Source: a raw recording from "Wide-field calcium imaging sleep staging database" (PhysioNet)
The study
A collection of GCaMP recordings from 12 mice at 16.81 Hz, each divided into 10 s epochs that the authors scored as wake, NREM sleep, REM sleep or artefact. It links cortex-wide calcium activity to sleep-wake state.

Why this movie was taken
It is one recording of many, not chosen for what it shows, and may be uneventful. It shows one minute of mouse Ms1; the authors scored all six 10 s epochs as awake. No stimulus or treatment is stated, nor is the exact GCaMP line. The single panel is a live widefield view of the whole dorsal cortex, front apparently up; outside the brain is black. Grey level reports processed GCaMP signal: mid-grey is baseline, white +0.9%, black -0.9%, with one contrast for the whole movie. Single cells are not resolved. The whole-brain mean appears to have been removed, so shared slow waves are hidden and regions can look opposed. There are 504 frames from 0 to 60 s (about 0.12 s apart), each the mean of 2 and enlarged 4-fold; the file check counts only about 252 as distinct. Scale not recorded.

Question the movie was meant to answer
How does calcium signal vary over time and between regions of the dorsal cortex during this scored minute?

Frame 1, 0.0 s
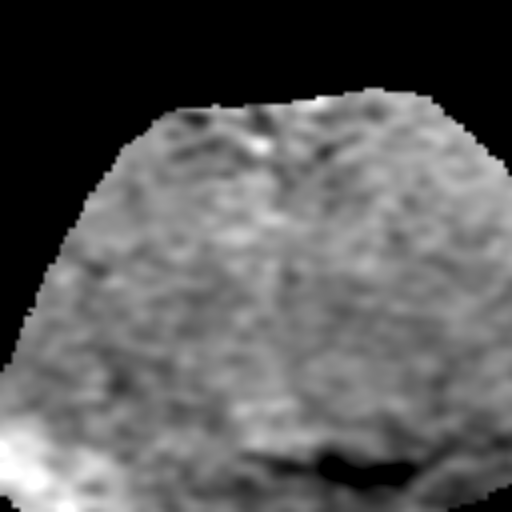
The dorsal cortex of an awake mouse is being read as a population. Each patch of GCaMP signal pools calcium entering many neurons as they fire and receive input, probably weighted toward superficial layers and the apical dendrites of deeper cells. Frontal and motor areas lie toward the front, somatosensory areas to the sides, retrosplenial cortex along the rear midline and visual areas behind. Thalamic, callosal and corticocortical axons link them, so in other widefield work matching areas of the two hemispheres often rise together. In wakefulness, cholinergic and noradrenergic input generally favours small, regionally varied activity over the large slow waves of NREM sleep. The recording asks how that regional balance shifts over a minute; because the shared signal appears to have been removed, a dark area need not be silent.

At this moment most of the cortex sits near baseline, with only weak, fine mottling and slightly raised signal near the frontal midline, so no broad area clearly dominates. The strongest departures are a high left posterior margin and a low band across the rear midline and right side. Their lack of a mirror-image partner, and the band's narrow shape, suggest blood-vessel, movement or edge effects at least as much as neuronal firing.

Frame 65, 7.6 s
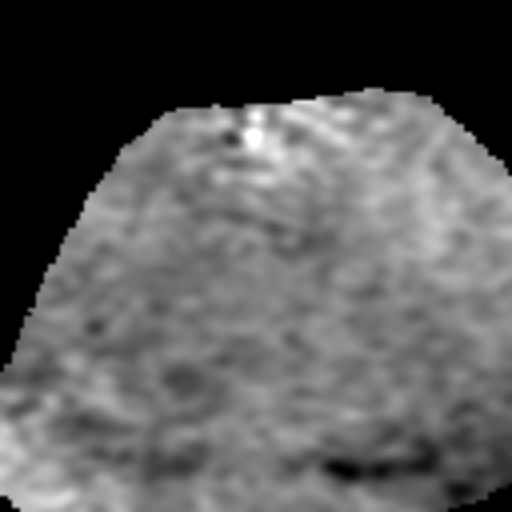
The awake cortex keeps its regional activity closely balanced over these 7.6 s: most of both hemispheres stays near baseline, and no area shows a sustained rise with a partner on the other side. This fits wakeful firing that is local and poorly synchronised, although removing the shared signal would also hide activity common to all areas.

The high left rear margin holds until about 6.5 s and then loses a third of its signal within half a second, while the low right rear band halves by about 4.5 s and then partly returns. Calcium transients reported by GCaMP usually fade within about a second or a few, so a slow change in blood volume, baseline or brain position is more likely than one burst of firing. The band may follow a large venous sinus. The same laboratory's published method corrects for haemoglobin absorption (PMC5648115); if it was used here, any blood effect is only what that correction left behind.

At the frontal midline, small high and low spots rearrange from one image to the next with almost no carry-over, which fits imaging noise at a dim edge better than motor-cortex firing. The right frontal and lateral cortex is now slightly raised, but too briefly to call a response.

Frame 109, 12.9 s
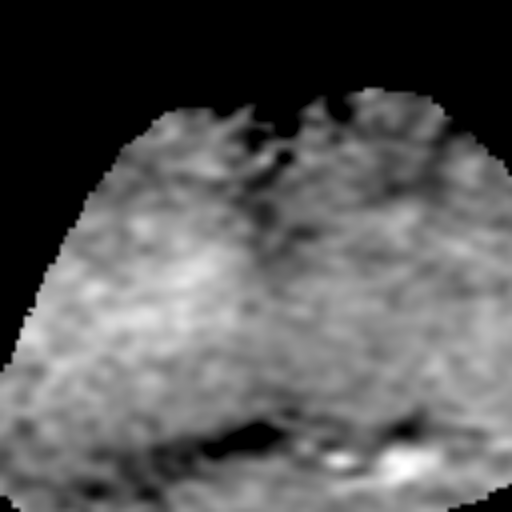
Between 12.5 and 12.9 s the quiet balance breaks. GCaMP signal rises by about 0.5% across the left central-lateral cortex, probably including somatosensory territory, and about half as much on the right, while the frontal midline falls. A broad rise this fast could be neurons firing during a body movement; in other awake mice, walking raises activity in somatosensory and motor areas (PMC10120783). With the shared signal removed, part of the frontal fall may be only relative.

Brain movement is a strong alternative, because the rear edge reverses within the same 0.25 s: the left margin loses its high signal, the low band now runs along the left and midline rear, and bright patches appear on the right. Opposite signs side by side suggest vessels or edges shifting under the camera. This weakens my earlier slow blood-volume explanation; a position offset that held until about 12.5 s now fits better.

Two milder changes come first. Medial frontal cortex dips by about 0.2% from 9.7 to 10.3 s with no central-lateral rise. From 11 to 12.4 s both central-lateral areas then sit about 0.1% low, slightly more on the right by the end, while frontal cortex is raised on both sides. Their rough symmetry and duration hint at linked cortical activity, with sensorimotor and frontal areas briefly opposed.

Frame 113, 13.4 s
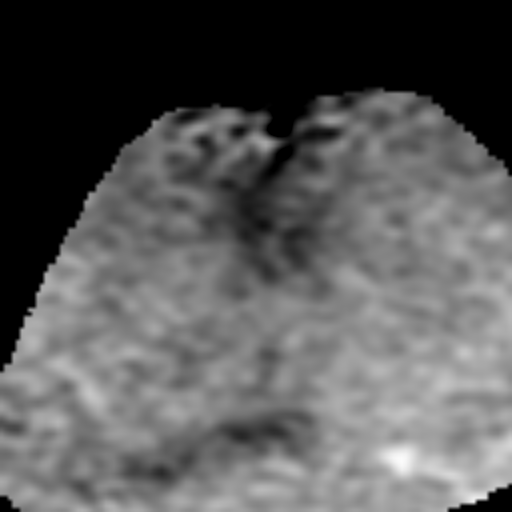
The left central-lateral rise subsides within half a second: its brightest, central part fades first, leaving a weaker lateral and rear remnant at 13.2 s and near-baseline signal at 13.4 s. Right posterior-lateral cortex rises in turn, to about 0.25% between 13.0 and 13.4 s, so areas farther back, perhaps parietal or visual, outlast the central peak on both sides. If neurons produced this, it looks like a brief burst followed by calcium clearance, with activity lingering behind it. The speed is plausible for a fast indicator, but a shift in brain position could reverse as quickly, and the bright right rear edge lies close to the right-sided rise.

Meanwhile the medial frontal cortex, probably including secondary motor areas, falls on both sides of the midline as one dip. The fall starts at 12.8 s, during the central-lateral rise, is deepest at 13.0 s and remains about 0.5% below baseline at 13.4 s; its small step-to-step variations are close to the measurement scatter. A relative drop in frontal activity could follow this course, as could displacement or changing blood near the midline vessels.

The rear low band weakens while the right bright patch largely persists, so the brain may be settling slowly after a movement, with much of its new offset retained.

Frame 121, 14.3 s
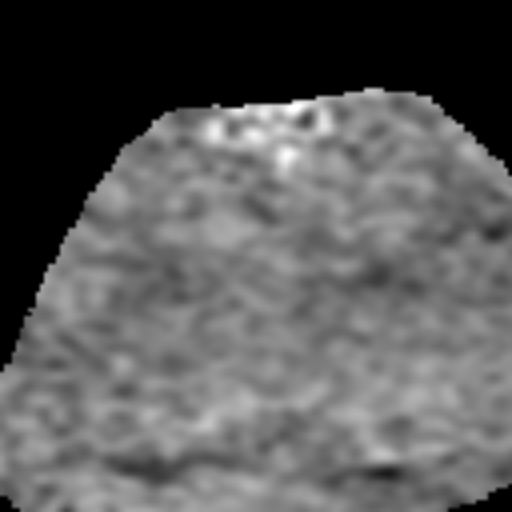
The medial frontal cortex recovers over about 0.9 s: its relative drop narrows by 13.5 s, persists more weakly around the midline through 13.8 s, lingers faintly to the right at 14.0 s and is almost gone by 14.3 s. This graded return is slow enough for GCaMP to follow, so a real decrease in frontal activity, or a relative one as other areas rose, is plausible. Settling tissue or changing blood volume could produce the same course.

The far frontal edge behaves differently: its small high and low spots rearrange at almost every step, as imaging noise at a dim edge would, although the edge as a whole brightens.

Behind, right posterior-lateral cortex stays slightly raised. The right bright patch at the rear edge fades and the midline part of the low band shrinks, leaving a thin left strip and, by 14.3 s, a low spot on the right. My suggestion that the new offset persists therefore weakens; the brain may be shifting partly back. Most cortex is again near baseline, consistent with a brief disturbance within wakefulness.

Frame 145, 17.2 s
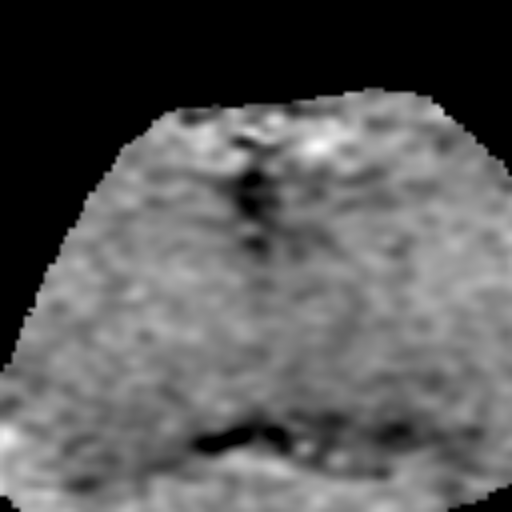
Medial frontal cortex sinks again, this time with no sensorimotor burst. The low starts along the midline by 15.3 s, broadens to both sides by 15.7 s and holds near 0.3% below baseline to about 16.4 s, still visible faintly on both sides at 16.7 s. A dip lasting more than a second suits reduced frontal firing as GCaMP would report it, or a slow change in blood volume; its narrow, darkest part probably follows the superior sagittal sinus.

At 17.1 to 17.2 s a narrower midline low returns deeper, and within the same 0.2 s the rear midline darkens abruptly beside a bright rim. Such paired edges appearing so quickly suggest brain displacement; changing venous blood volume, which absorbs light, could add to it. Before this, the right rear band had strengthened around 14.5 to 15.5 s and then weakened. This weakens my view of the rear edge as settling after one disturbance: shifts appear to recur.

Right frontal cortex, probably motor, rises from about 14.7 to 15.5 s and fades by 15.7 s, a plausible GCaMP transient. It is one-sided, however, and the right rear edge darkens over the same second, so a small shift in position could contribute.

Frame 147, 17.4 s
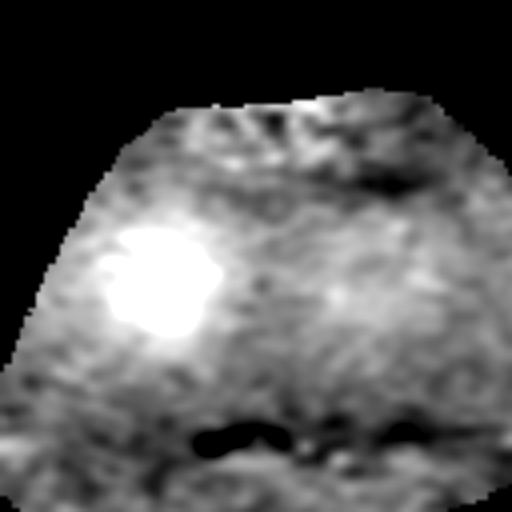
Neurons in the left central-lateral cortex, probably the somatosensory limb area and perhaps adjoining motor cortex, appear to fire together in a strong burst. GCaMP signal is only slightly raised at 17.2 s, averages about 0.5% over the area by 17.3 s and exceeds the +0.9% display limit over a broad, compact patch by 17.4 s, so its true peak is hidden. Growth in place within about a quarter of a second, without a matching dark edge, fits calcium entering a connected population better than displaced vessels; blood-volume responses usually take longer. Sensory feedback from a right-limb movement could drive it, since passive forelimb displacement activates the opposite forelimb somatosensory and motor cortex (PMC10097678), though the limb is not seen and an unrecorded touch is possible.

The right counterpart follows one step later, reaching about 0.4% at 17.4 s, consistent with callosal input or a two-sided movement. The similar left-sided rise at 12.9 s now looks more neuronal than I judged.

The rear midline was already darkening 0.1 to 0.2 s before the burst and deepens further with it, while the midline frontal low fades and a sharp right frontal low appears. The brain has therefore probably shifted too; in other head-fixed mice, locomotion onset, chewing and licking move the brain within the skull (PMC12119086). GCaMP's lag means firing could have begun with the shift.

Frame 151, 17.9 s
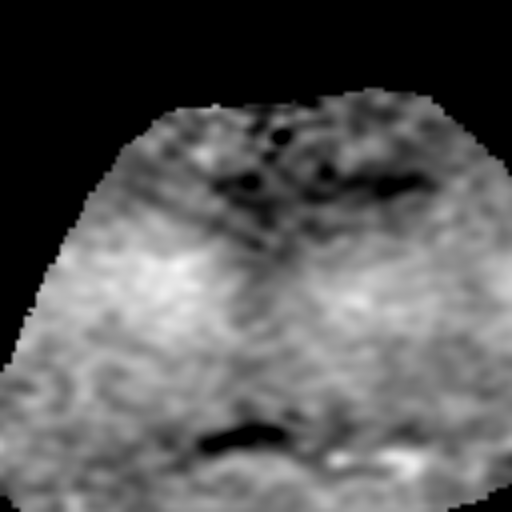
The left central-lateral population ends its burst, and calcium clearance probably now dominates over new firing. GCaMP stays above the display limit through 17.5 s, shrinks to a small core by 17.7 s and leaves a broad rise of about 0.55% by 17.9 s. Because the patch fades largely in place, it looks like a local response ending rather than a wave travelling across cortex. The weaker right counterpart peaks near 0.5% at 17.5 s and fades to about 0.3% alongside it, leaving both central-lateral areas raised together, which fits linked sensorimotor networks or continuing movement, though no movement is seen.

Right frontal cortex has been low since the burst began, and medial frontal cortex now joins it, falling to about 0.5% below baseline as the low extends backward along the midline. At 12.9 s, too, the frontal fall began within about 0.1 s of the rise and outlasted it, so this may be a recurring pairing. Removing the brain-wide mean cannot explain it alone: the visible burst would lower other areas by only about 0.1%, and that should ease as the burst shrinks. A real frontal decrease, vessel absorption or movement must contribute; the sharp dark spots favour the last two. The persistent rear midline low still looks vascular or motion-related.

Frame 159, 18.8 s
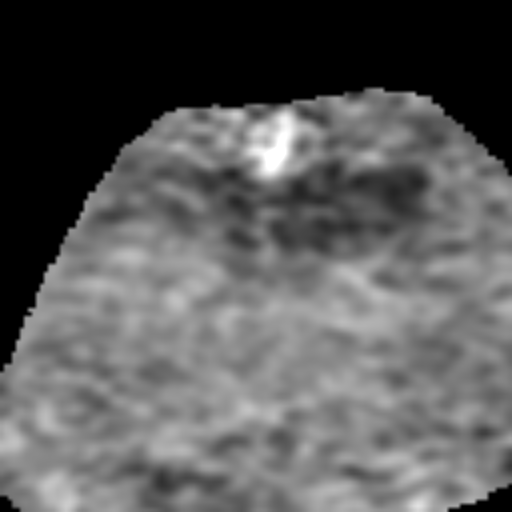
The central-lateral populations on both sides return toward baseline together: their paired rise is still clear at 18.3 s, weak by 18.5 s and down to a remnant by 18.8 s, about a fifth of the displayed peak on the left. This shared decline fits reduced firing in linked sensorimotor areas, with calcium being cleared and GCaMP releasing it. The left side rose in about a quarter of a second and has taken more than a second to fade.

The medial frontal low outlasts the burst. It softens at 18.0 s, deepens at 18.3 s, then stays as a broad patch weighted to the right, probably over motor cortex. Its persistence after the sharp spots rearrange weakens my vessel-or-movement preference: reduced frontal activity, or a slow rise in light-absorbing blood volume, is now at least as plausible, and mean removal driven by the burst cannot explain it.

The far frontal midline brightens abruptly at 18.5 s beside a dark notch, then keeps changing shape, suggesting displacement around the sagittal sinus more than local firing. The rear midline low fades over the same interval, so the brain may be shifting again.

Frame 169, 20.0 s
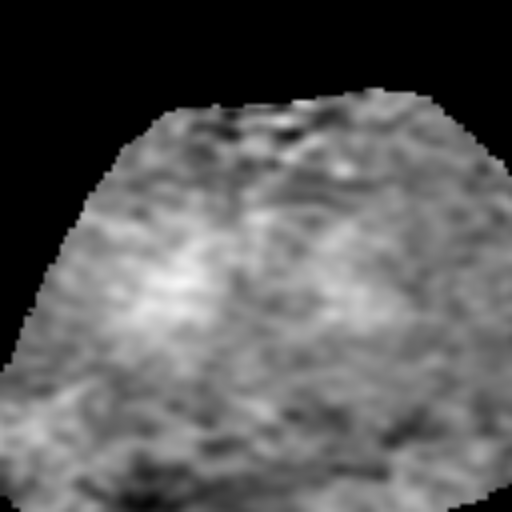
Neurons in both central-lateral cortices, probably sensorimotor limb areas, appear to fire together again. GCaMP signal rises faintly on the left from 19.6 to 19.8 s, then broadly on both sides by 20.0 s, reaching about 0.5% on the left and 0.2% on the right, each well below its level in the 17.4 s burst. This third left-weighted rise, after those near 12.9 and 17.4 s, strengthens the case for a network recruited repeatedly, perhaps by body movements or their sensory feedback. The simultaneous right partner fits callosal coupling or two-sided input, and two matching patches are hard to explain by displaced vessels.

Before this rise, the medial frontal low largely recovers by 19.1 s, lingers on the right at 19.2 s and is nearly gone by 19.4 s. The far frontal midline stays bright through that recovery, then breaks up, so the two probably have different causes, the latter more likely vascular or motion-related. The rear low band deepens from 19.2 s, ahead of the new rise, so mean removal driven by this burst did not start it.

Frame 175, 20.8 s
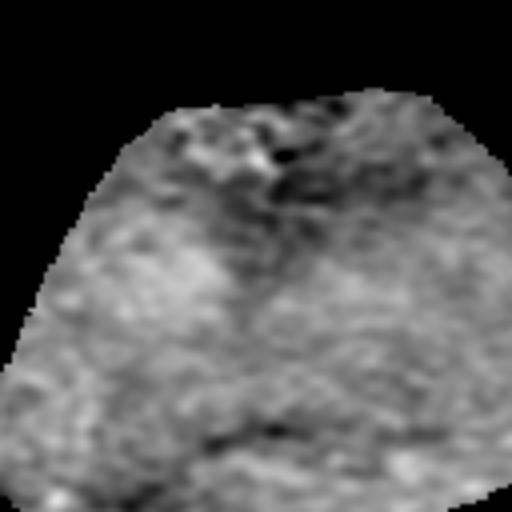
The left central-lateral population peaks near 20.2 s, then its firing probably drops and calcium clearance takes over. GCaMP signal loses more than a third of its rise by 20.4 s, then barely changes, so roughly two-thirds of the peak remains at 20.8 s. That slower tail suggests some neurons keep firing, or simply slow indicator decay. The smaller right partner falls and then levels off in about the same proportion, so the two sides share a time course but are not equally driven.

Medial frontal cortex, probably secondary motor, falls as this burst subsides. The low begins as a faint band from 20.2 to 20.3 s, grows by 20.5 s and becomes deep at 20.8 s, weighted to the right and reaching back along the midline. Frontal lowering thus accompanies a sensorimotor burst for the third time, here lagging it by about half a second, perhaps as suppression after recruitment. It deepens while the burst shrinks, so mean removal driven by that burst is again a poor explanation. Sharp frontal spots and a rear midline dark line with a bright rim show that movement or venous absorption could still contribute.

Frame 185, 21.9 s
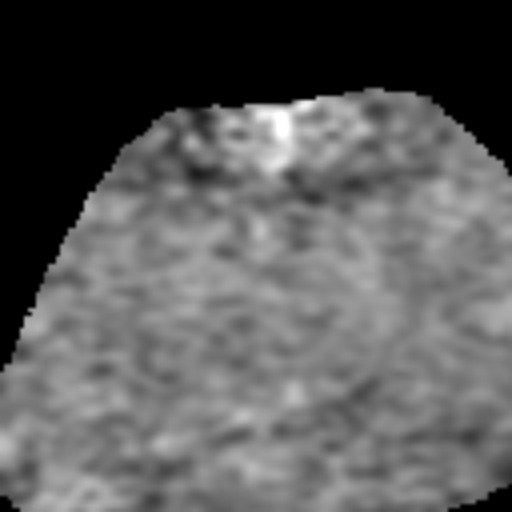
The cortex-wide pattern relaxes toward balance as both halves of the burst-then-frontal-low sequence wind down. The left central-lateral tail persists weakly through 21.1 s and largely merges with baseline by 21.6 s, consistent with calcium clearance after reduced firing.

Medial frontal cortex recovers from back to front: the low loses its midline extension by 21.4 s, narrows to a right-weighted band through 21.7 s and is faint by 21.9 s. This roughly one-second return resembles the earlier recoveries. Frontal neurons may be resuming activity, although the front-most remnant lies beside a probable vessel or motion zone.

There, the far frontal midline switches from dark spots to a bright patch between 21.1 and 21.6 s, then brightens further, much as it did at 18.5 s. Because this again accompanies the sequence, my view that the two have different causes may be too strong; one body movement could drive both neuronal activity and sinus displacement. The rear midline line also fades, fitting partial repositioning.

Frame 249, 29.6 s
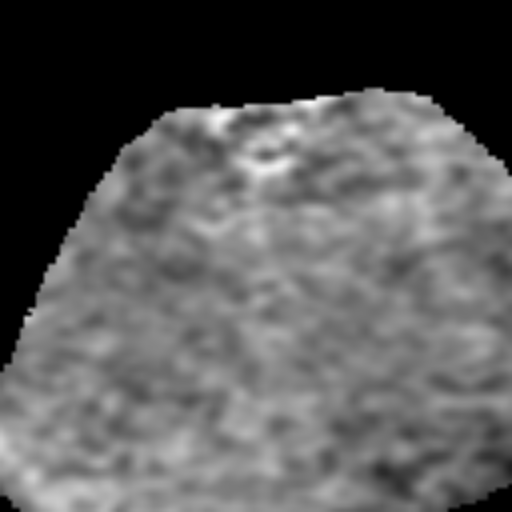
The linked sensorimotor network briefly swings the other way: by 23.3 s both central-lateral cortices sit below baseline while the midline frontal cortex is raised. At 24.5 s the paired low is weighted to the right and the midline rise is weaker; by 25.8 s both have largely eased. Symmetry favours a shared drop in firing, perhaps after movement stops, although light-absorbing blood arriving after the 20.2 s burst could also darken these areas. The midline rise may be only relative, or vascular along the sagittal sinus.

The network is then recruited once more, weakly and very briefly. Both central-lateral areas rise at 27.8 s, reach about 0.2% on the left and 0.1% on the right at 27.9 s, and are back at baseline by 28.0 s. A rear midline line darkens in the same steps, so a small body movement that also shifts the brain is a good candidate. Medial frontal cortex, right-weighted, falls with the rise rather than after it, stays low for about a second and has mostly recovered by 29.6 s. This repeats the pairing of sensorimotor rise and frontal low, but the simultaneous start argues for a shared drive or shared displacement rather than frontal suppression triggered by the burst.

A sharp far-frontal low at 25.8 s still looks like a sinus, movement or dim-edge effect.

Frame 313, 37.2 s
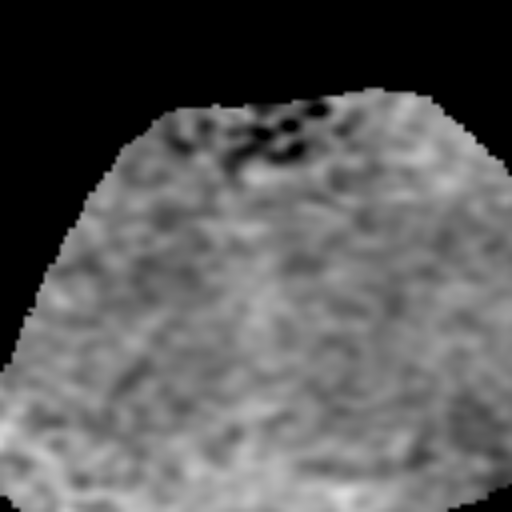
Medial frontal cortex, probably motor, keeps dipping and recovering with no sensorimotor burst. A right-weighted low of about 0.2% is present from 30.8 to about 32.3 s, lifts by 32.7 to 33.2 s, returns to nearly 0.3% from 33.7 s and is faint by 36 s. Central-lateral cortex stays close to its resting level throughout and the rear edge shows no abrupt shift. These two dips therefore do not depend on sensorimotor recruitment or on a visible brain displacement, and frontal cortex may fluctuate partly on its own.

At 32.1 and 34.7 s the low lies in the cortex beside a paler midline strip, probably the sagittal sinus. This favours a tissue source, either reduced firing or capillary blood volume, over sinus displacement. Posterior cortex stays at baseline while frontal cortex dips, so no opposing visual response is evident.

By 37.2 s sharp far-frontal spots are deep although the broad low has gone, so my earlier suggestion of one shared cause now looks less likely. The spots change from one image to the next without carry-over, as imaging noise at a dim edge would.

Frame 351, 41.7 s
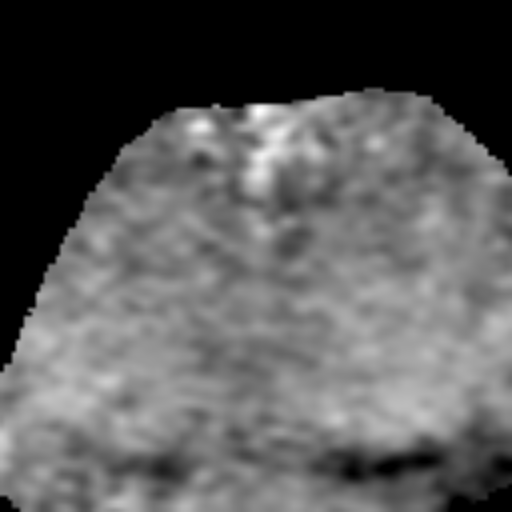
The awake cortex stays near balance until about 40.7 s, then a broad network is recruited, mostly behind the earlier bursts. GCaMP rises first in right central-lateral and left lateral-rear cortex, the latter perhaps whisker somatosensory territory, and at 41.2 s both hemispheres are raised together, to nearly 0.4% on the left rear and about 0.2% in both central-lateral areas. The central rise ends within about 0.3 s. Posterior-lateral cortex, perhaps including parietal and visual areas, stays raised on both sides to 41.7 s, with the right side rising later than the left. Activity may therefore pass from sensorimotor to posterior areas, though far more weakly than the 17.4 s burst.

Medial frontal cortex falls by about 0.3% in the same step as the 41.2 s rise and recovers abruptly around 41.6 s. Frontal lowering again accompanies sensorimotor recruitment, starting with it rather than after it.

The rear band begins to darken at 40.8 s and deepens, mostly on the right, while the far frontal midline turns from dark to bright. Band and rise also coincided near 12.9, 17.4, 20.0 and 27.9 s, so one body movement may both recruit cortex and shift the brain or its sinuses, and some of the frontal fall could be displacement.

A small low beside the right frontal midline appears at 39.5 s and persists weakly; a local activity drop or a vessel would fit.

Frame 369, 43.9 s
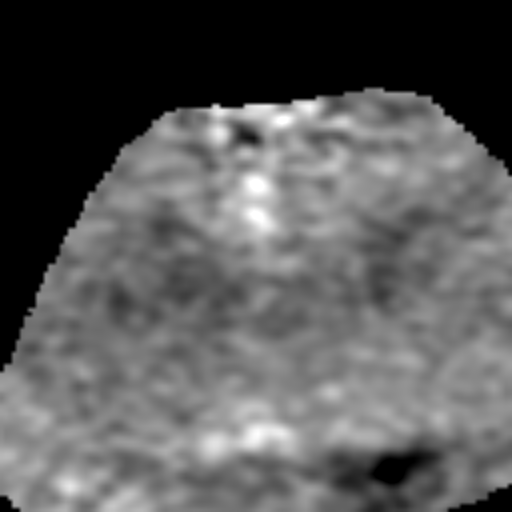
The linked sensorimotor areas again swing below baseline together, repeating the pattern at 23.3 s. Both central-lateral cortices darken by 43.2 s, the left more strongly, and remain modestly low at 43.9 s. The symmetry and persistence favour a shared drop in firing. Blood arriving after local activity could also absorb light, but the preceding rise lay mostly farther back, so that fits less well. The posterior-lateral rise itself persists to 42.1 s, fades by 42.8 s, then partly returns at 43.2 to 43.5 s, so visual or parietal populations may be rising as sensorimotor ones fall, though mean removal could exaggerate this opposition.

A narrow frontal midline strip brightens from 42.5 s, before the paired low, so that low did not create it through mean removal. Its shape suggests the superior sagittal sinus, through displacement or reduced blood absorption. A rear midline patch brightens alongside it while the right rear low persists, favouring a shared vascular or movement cause. The small right frontal low broadens through 42.5 s, then largely clears.

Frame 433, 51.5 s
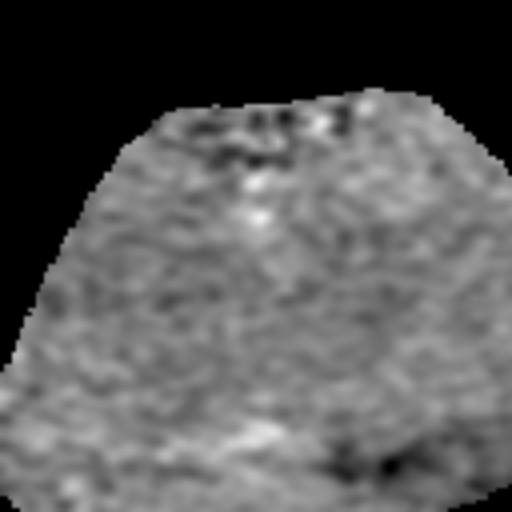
The sensorimotor network spends most of this interval slightly below baseline. The left central-lateral low first lifts in a single step at 44.0 s, when left frontal and central cortex brighten for about 0.3 s without a comparable right rise. Both sides then sink again, reaching about 0.2% below baseline at 45.2 to 45.7 s, and the right largely recovers from 46 s. From 47.4 s the left stays low by 0.1 to 0.2% almost continuously, easing only slightly by 51.5 s, while the right remains near baseline. A lasting fall in firing, perhaps during quieter moments between movements, could explain this, as could a slow rise in light-absorbing blood volume.

Frontal cortex does the opposite. It rises on both sides as the central-lateral areas reach their lowest, peaks at nearly 0.4% on the right around 46.2 s, and then stays moderately raised, mainly on the right. Two symmetrical frontal areas beside the sinus suggest motor cortex becoming relatively more active as sensorimotor cortex quietens.

The frontal midline strip and a rear midline patch stay bright, and the right rear stays dark, throughout: too long and too fixed for one GCaMP transient. This favours the sinuses seen from a new brain position held since about 42 s. If the sinus carries little neuronal signal, removing a hidden cortex-wide fall would also brighten it, so I dismissed mean removal too firmly at 43.9 s.

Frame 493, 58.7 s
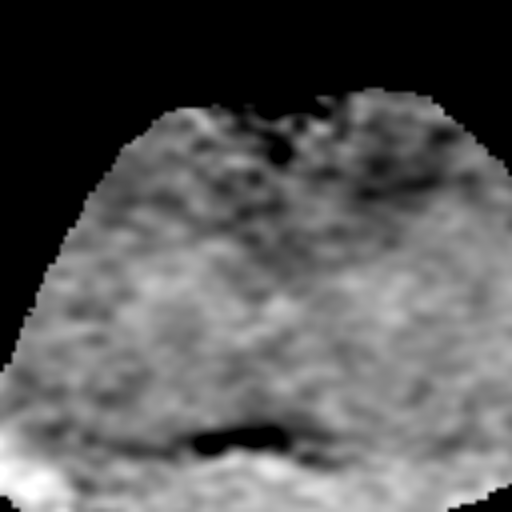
The frontal and sensorimotor networks trade places, with most of the change coming at the end. Central-lateral cortex stays slightly low, mainly on the left at 52.7 s and on the right at 56.3 s, while right frontal cortex, probably motor, rises modestly at 53.9 s, evens out at 55.1 s and rises again with the midline by 57.5 s. That spread into a broad band suggests frontal neurons becoming more active, so the sinus alone no longer explains the frontal brightening.

The reversal takes about a quarter of a second. From 58.4 to 58.6 s both central-lateral areas rise, to only about 0.2% on the left and less on the right. Medial and right frontal cortex drops by more than 0.5% from 58.6 s, about 0.1 s behind, and is deeply low at 58.7 s. The sensorimotor rise is thus weak, and the frontal fall larger than it, so the burst is unlikely to have caused the fall; a shared drive fits better.

A shared displacement also fits. In the same steps the left rear margin brightens, the right rear low vanishes and a black midline line with a bright rim appears, ending an edge pattern that had been stable since about 42 s. The brain has probably shifted, perhaps with body movement, so part of the frontal reversal may be optical.

